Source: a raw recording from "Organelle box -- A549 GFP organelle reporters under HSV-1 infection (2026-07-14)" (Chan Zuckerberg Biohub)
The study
Live A549 human lung adenocarcinoma cells, each well carrying one GFP-tagged organelle marker, were left uninfected or given mCherry-tagged herpes simplex virus 1 (HSV-1) at MOI 3 and imaged on a spinning-disk confocal.

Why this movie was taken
It is one of 32 infected fields (wells C3, D3) for this marker; 18 uninfected fields (A3, B3) are controls. It was not chosen for what it shows. Four panels of one field: top left, GFP labelled ATG101 (autophagosome formation sites), but the name is doubtful: the pattern matches EDC4 (P-bodies) on the archive's other plates, so lines may have been swapped; top right, label-free phase, one plane; bottom left, viral mCherry, which fills infected cells, one plane; bottom right, Hoechst (DNA), one plane. Seven frames at 0, 3, 6, 9, 12, 15 and 18 h after virus was added; 0.351 µm per pixel. GFP is a maximum projection that may not span the whole cell depth. Fluorescence is reduced in size, at gamma 0.7 and fixed contrast; the brightest parts can saturate. Bleaching, drift and focus are uncorrected. Cells can move, divide or detach unseen between frames.

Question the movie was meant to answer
Do the GFP pattern, cell shape, viral mCherry and DNA stain change over 18 h after virus is added, and if so when and in which cells?

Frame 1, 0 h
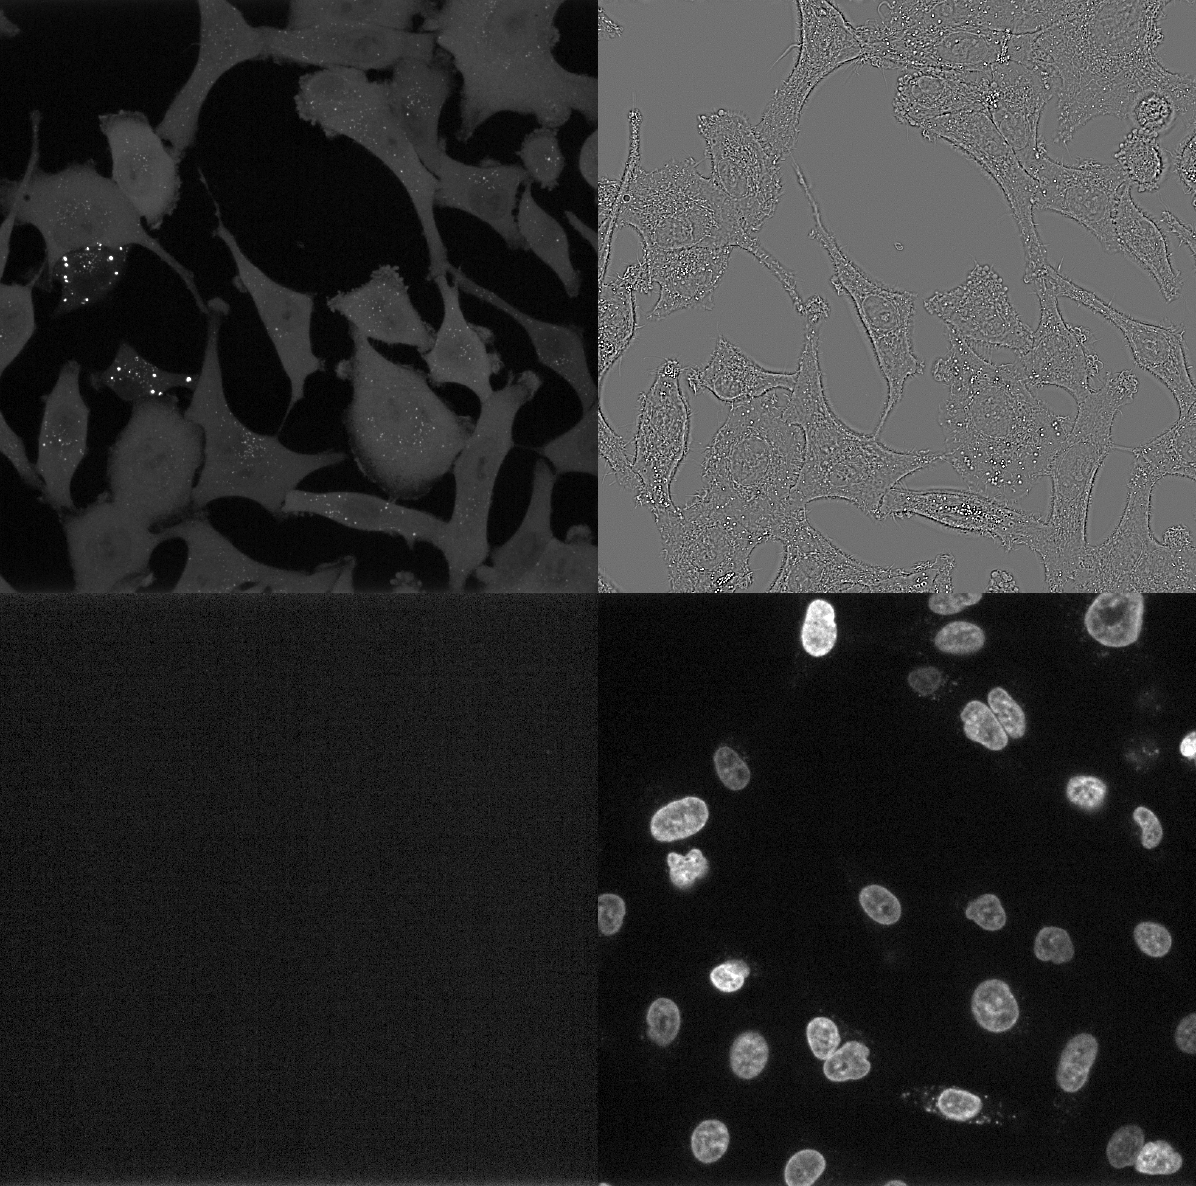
These are A549 lung carcinoma cells just given HSV-1, and at 0 h they show no sign of viral gene expression: viral mCherry is at background everywhere. That is expected, because HSV-1 must first fuse with the cell, ride microtubules to the nucleus and inject its DNA there before it can be transcribed. At MOI 3, chance alone would leave about 5% of cells without an infectious particle, so most should be at risk, though perhaps not in synchrony.

Most cells are spread or spindle-shaped, with long processes and intact oval nuclei; a few at the upper right are already rounded. The GFP protein is mostly diffuse in the cytoplasm, with fine puncta in many cells. If it is ATG101, puncta would mark autophagosome initiation; if EDC4, P-bodies, where mRNA is decapped and stored. This frame cannot settle which.

Two cells on the left instead hold a few large, bright granules in dim cytoplasm, as if the protein had condensed out of the soluble pool. Their nuclei are bright and compact, one of them lobed. Well-spread cells with the same dim cytoplasm and large granules occur in an uninfected field at 0 h, so this is a pre-existing variant of the line rather than a response to virus; whether it reflects stress, low expression or another cell state is unknown. It is baseline variation against which later changes must be judged.

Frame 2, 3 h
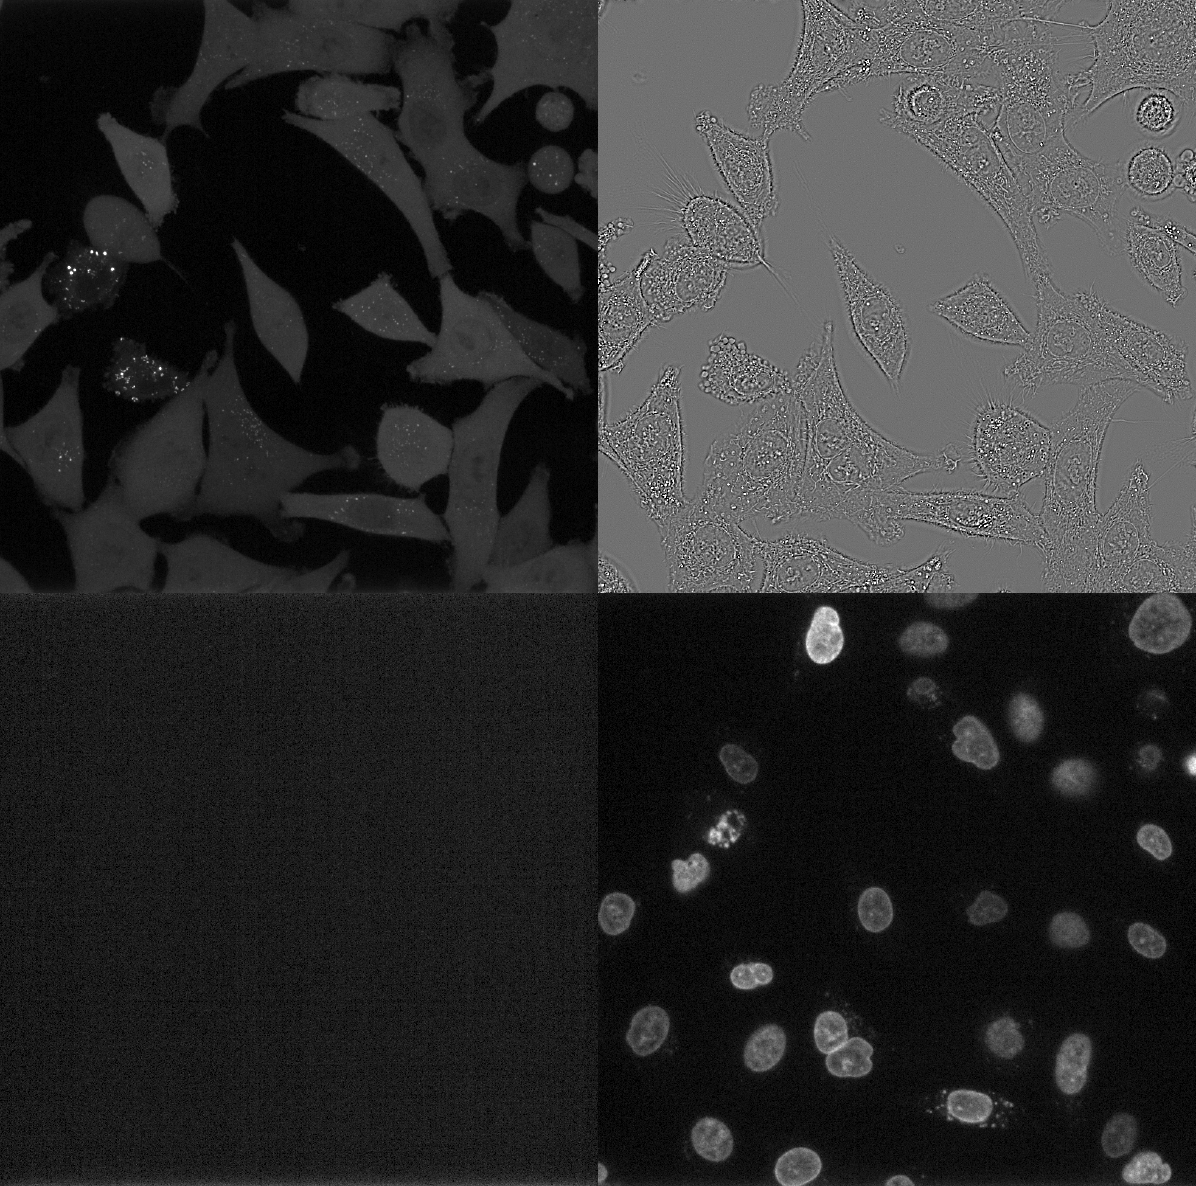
The cells show no detectable viral mCherry at 3 h, but several have pulled in their edges. This doesn't rule out infection: in other HSV-1 work immediate-early genes are on by now, while an mCherry reporter may come later and must also mature.

The broad cell at the left, beside the granule-bearing cell, has contracted to a compact body trailing retraction fibres, and its smooth oval nucleus has become coarse chromatin clumps. Rounding plus condensation suggests early mitosis; apoptosis or early viral damage could look similar. The large cell right of centre has also drawn in on retraction fibres, and the central spindle cell has lost its long tail. Their nuclei aren't clumped, so this is loss of adhesion, and probably an early effect of virus: cells cover slightly less of this field than at 0 h (from about 55% to 51%), while uninfected cells spread over the same 3 h. In other work, HSV-1's RNA-degrading vhs protein acts early, and integrin-adhesion genes are among those it turns down (PMC7925104).

Fine GFP puncta have become fewer, but they do so in uninfected fields too, so this is probably recovery from handling. The lower granule-bearing cell now holds more, smaller granules and has a knobbly outline, so its condensates are dynamic. Many nuclei look dimmer, by about a quarter to a third. Uninfected nuclei lose under a tenth, so bleaching alone doesn't explain it; nuclei lifting out of the focal plane as cells retract could.

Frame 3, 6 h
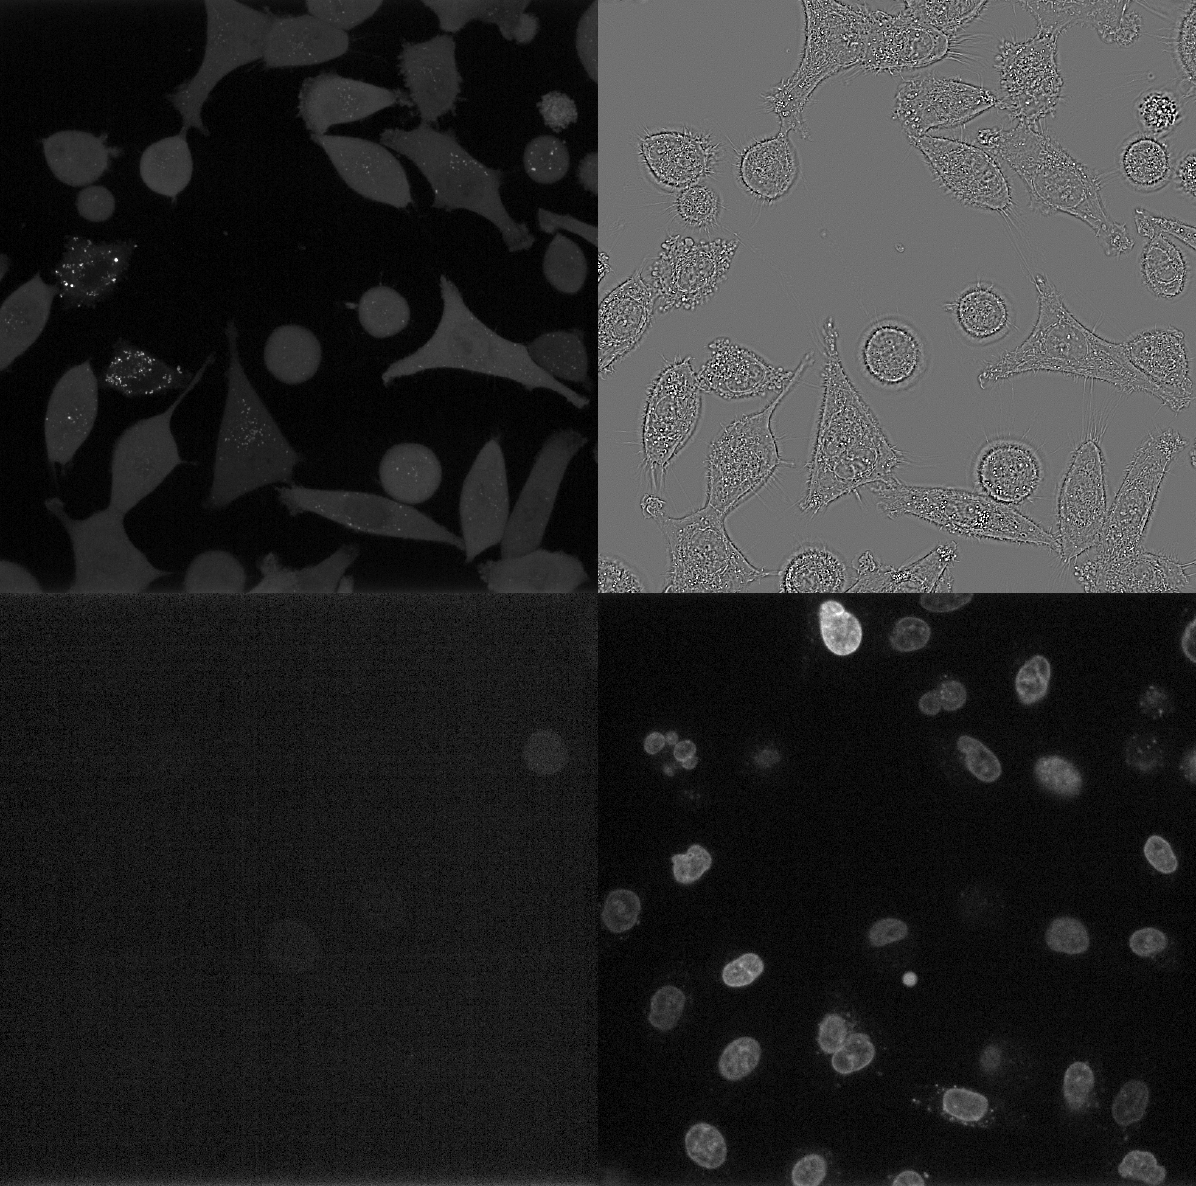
The virus has begun detectable gene expression in a few cells. Viral mCherry clearly fills the lower of the two rounded cells at the upper right, and is barely above background in two newly round cells near the centre: the former central spindle cell and the wedge-shaped cell to its right. A teardrop-shaped cell at the upper left and a cell at the right edge are at the limit of detection. The spindle and wedge cells were attached at 3 h, so shape loss and reporter onset fall within the same 3 h.

Retraction also affects cells without visible mCherry. The large cell right of centre is now a ball and many neighbours have narrowed, so cells cover only about 36% of the field. Uninfected cells instead keep spreading and closing gaps, so most of this retraction belongs to the infection, and the reporter probably lags viral effects on adhesion. Dim nuclei in round cells probably sit above the focal plane.

The cell with clumped chromatin was probably in faulty mitosis: a large cell with several small, smooth nuclei and a smaller one with little visible DNA now lie nearby. Apoptosis remains possible. Both granule-bearing cells keep their condensates without mCherry, so these still look independent of viral expression.

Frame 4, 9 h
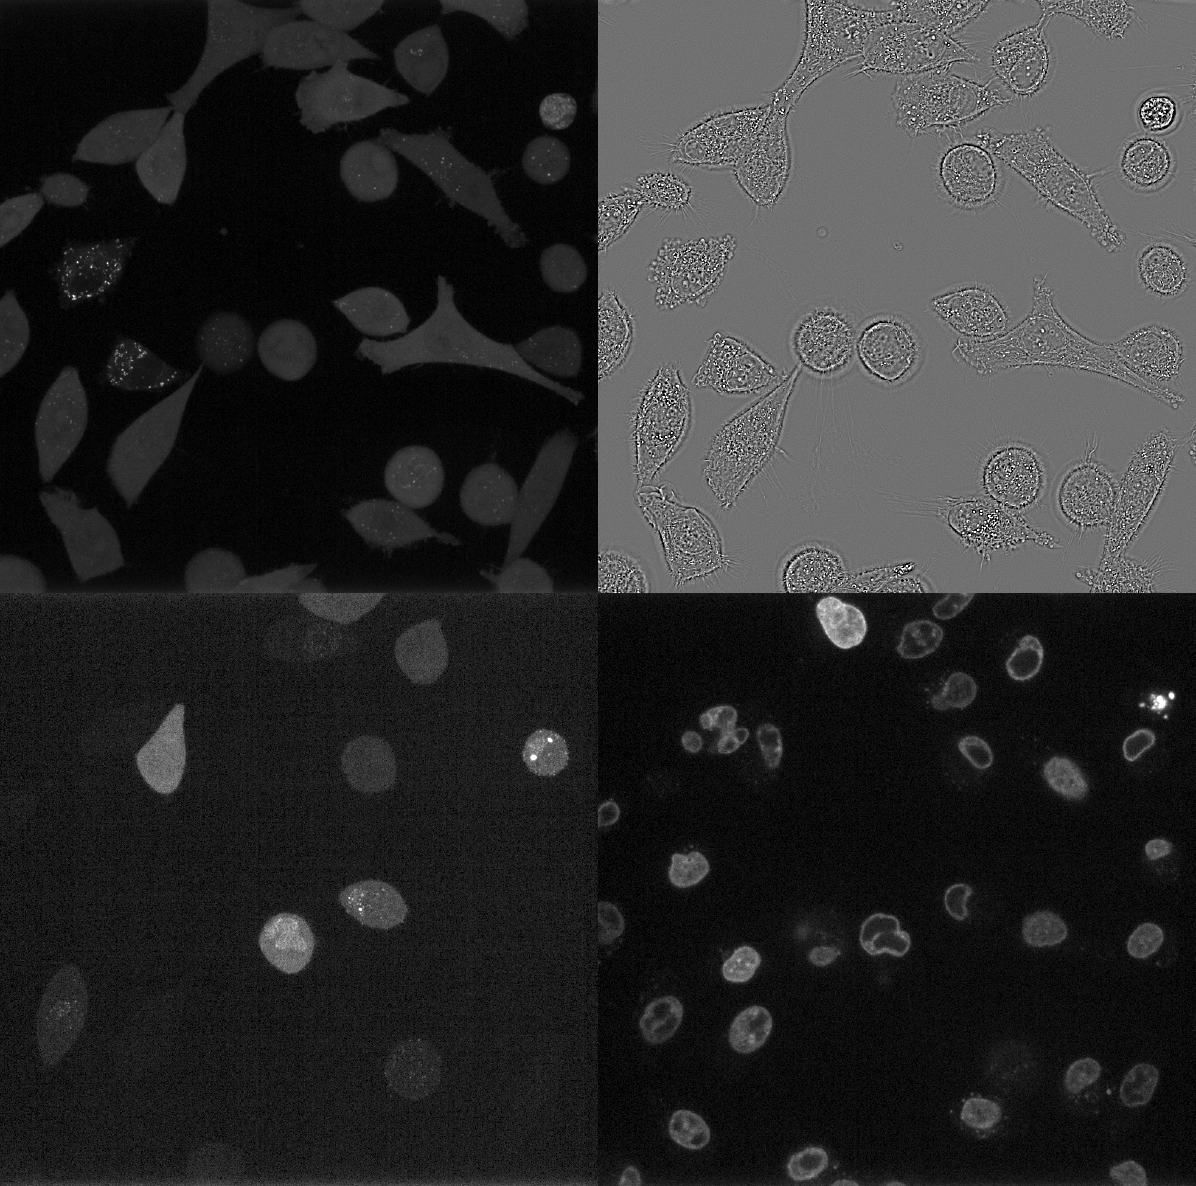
The virus has now moved into strong expression, probably with DNA replication, in a growing minority of cells: about twelve are clearly mCherry-positive, with three more faintly so, at widely different levels. In the former central spindle cell mCherry is brightest inside the nucleus, where Hoechst has hollowed out and been pushed to a thin rim. In other HSV-1 work, viral replication compartments expand and displace host chromatin this way (PMC6832731). Rimmed nuclei also appear in other mCherry-positive cells, but in neither of two uninfected fields examined. Two cells hold bright mCherry foci over or beside the nucleus, and others finer specks; their nature is uncertain.

The large cell that balled up by 6 h is now faintly positive, with fine specks, supporting a lagging reporter. The multinucleate cell is also faintly positive and its small nuclei already have gaps. But the former wedge-shaped cell has re-elongated while positive, so rounding is neither permanent nor a reliable stage marker. The triangular cell, which carries two nuclei, has rounded without detectable mCherry, and the upper-right blebbed cell, also negative, now has bright DNA fragments, suggesting apoptosis.

The GFP puncta show no consistent infection-linked change yet; both granule-bearing cells remain mCherry-negative.

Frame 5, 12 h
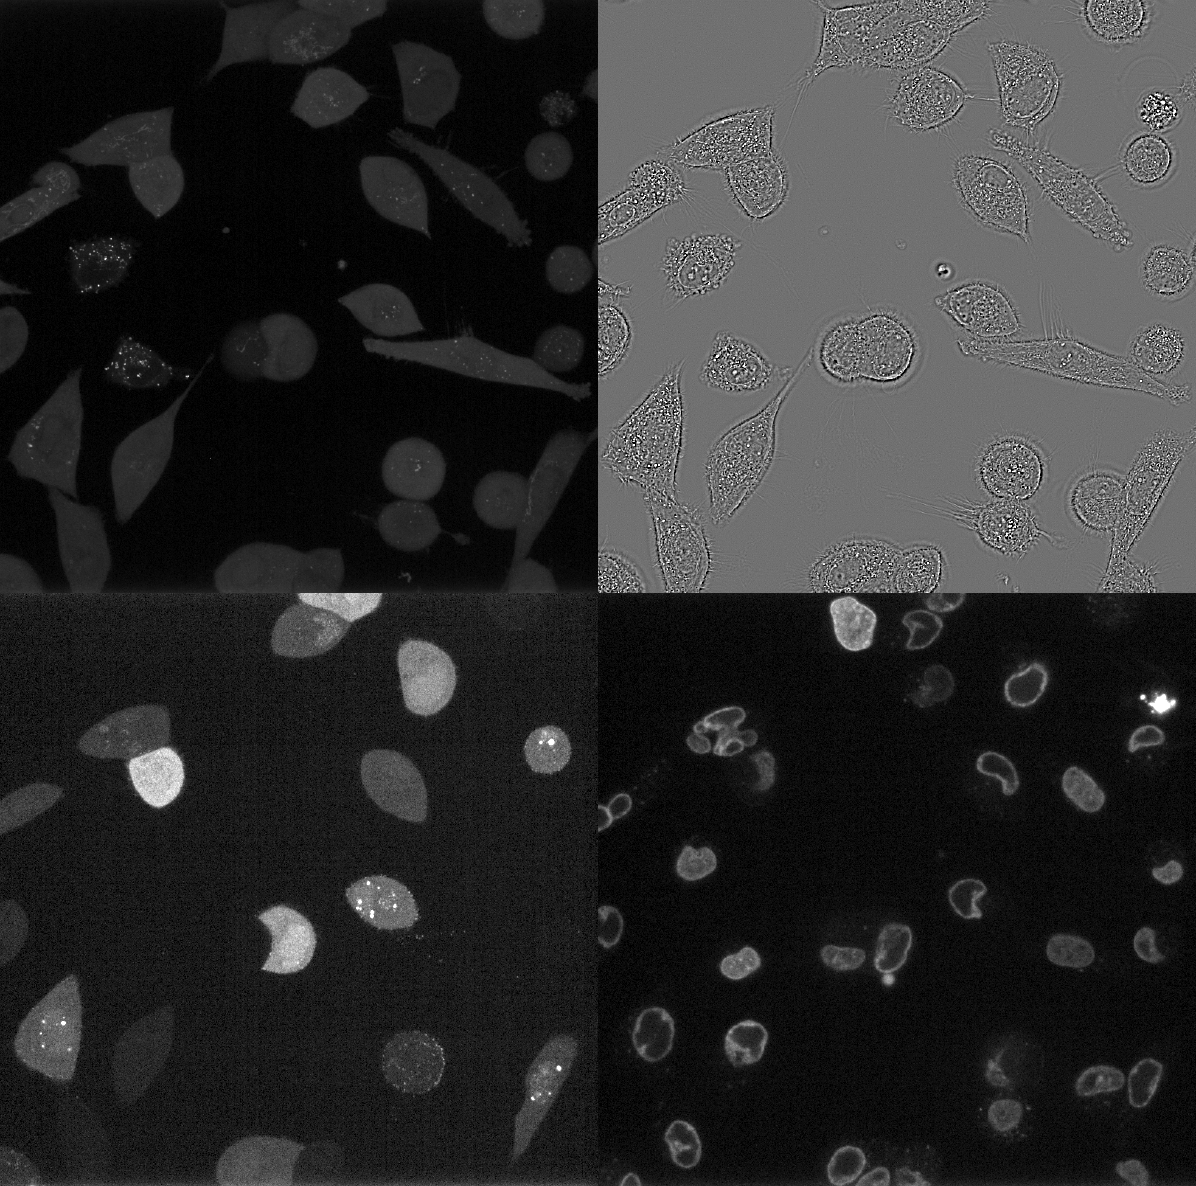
The virus has spread its gene expression to more cells and probably advanced DNA replication within many: about twenty are now mCherry-positive, against twelve clear and three faint at 9 h, still at very different levels. Onset tracks chromatin clearing. The multinucleate cell, now clearly brighter, has several hollowed nuclei, and the faintly positive spindle cell at lower left has lost chromatin from much of a previously filled nucleus. Clearly negative cells, including both granule-bearing ones, mostly keep filled nuclei. A few negative cells show gaps, consistent with a lagging reporter.

The former central spindle cell now curves around its negative neighbour, and mCherry stops sharply between them, so they have not visibly mixed cytoplasm.

Bright mCherry foci have grown in the wedge-derived cell and appeared in others, over or beside the nucleus; viral assemblies or vesicles are possible. In the weakly positive round cell at lower right, fine specks now line the cell edge. Another positive cell has re-elongated from a ball, confirming that rounding can reverse.

The GFP protein is reorganising: in several positive cells scattered puncta have given way to clusters and curved strings beside the nucleus, rather than the small separate dots of uninfected cells at 12 h. Not every positive cell does this, and granules moving during the stack could draw some strings.

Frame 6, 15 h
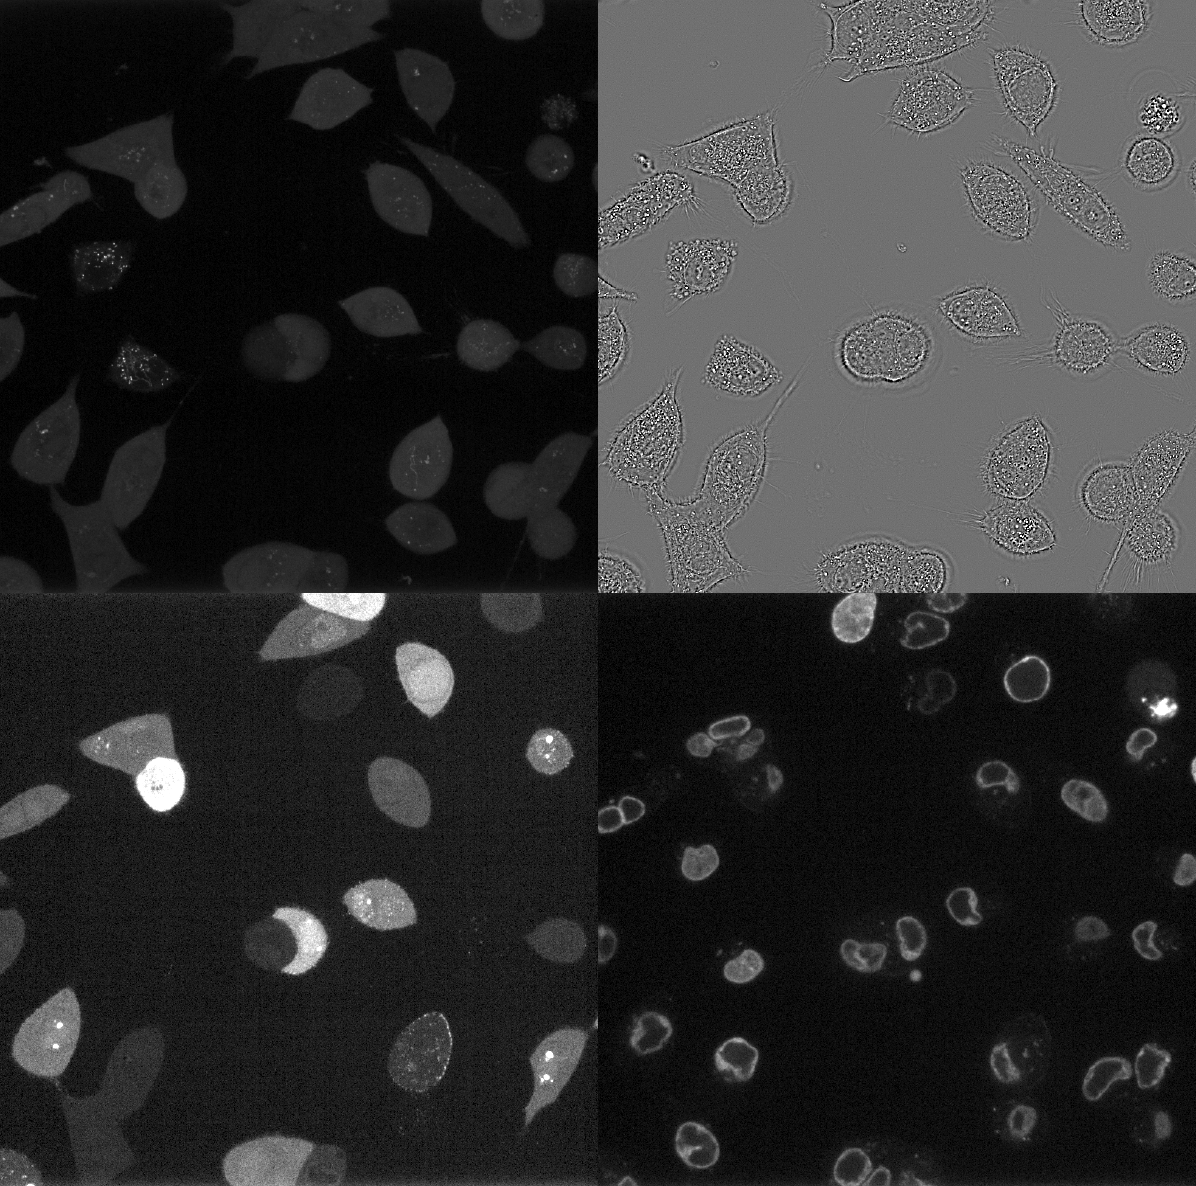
The virus keeps starting gene expression in new cells at different times: about four more show faint mCherry, bringing the total to roughly 24, while many earlier positives brighten. These could be late starters from the first inoculum or second-round infections; the movie cannot separate them. The negative partner in the central pair illustrates onset: it now has faint mCherry, and its filled nucleus has opened into gaps, yet the boundary with its bright neighbour stays sharp, so independent infection is more likely than fusion.

One strongly positive cell at the upper right now has a nearly circular nucleus with only a thin Hoechst rim and mCherry enriched inside, consistent with replication compartments filling it. At lower right, two cells without diffuse mCherry also have newly hollowed nuclei, so clearing may precede the reporter.

The weak positive at lower right has re-elongated. The mCherry specks it has carried since 9 h, and along its edge since 12 h, are now brighter; they could be surface-bound virus, exiting virus or vesicles. The negative long spindle cell has rounded up, tethered to its newly positive neighbour. Both granule-bearing cells remain negative with filled nuclei. GFP clusters and curved strings persist in several positive cells, but the lower granule-bearing cell has strings too, so these do not require detectable viral expression.

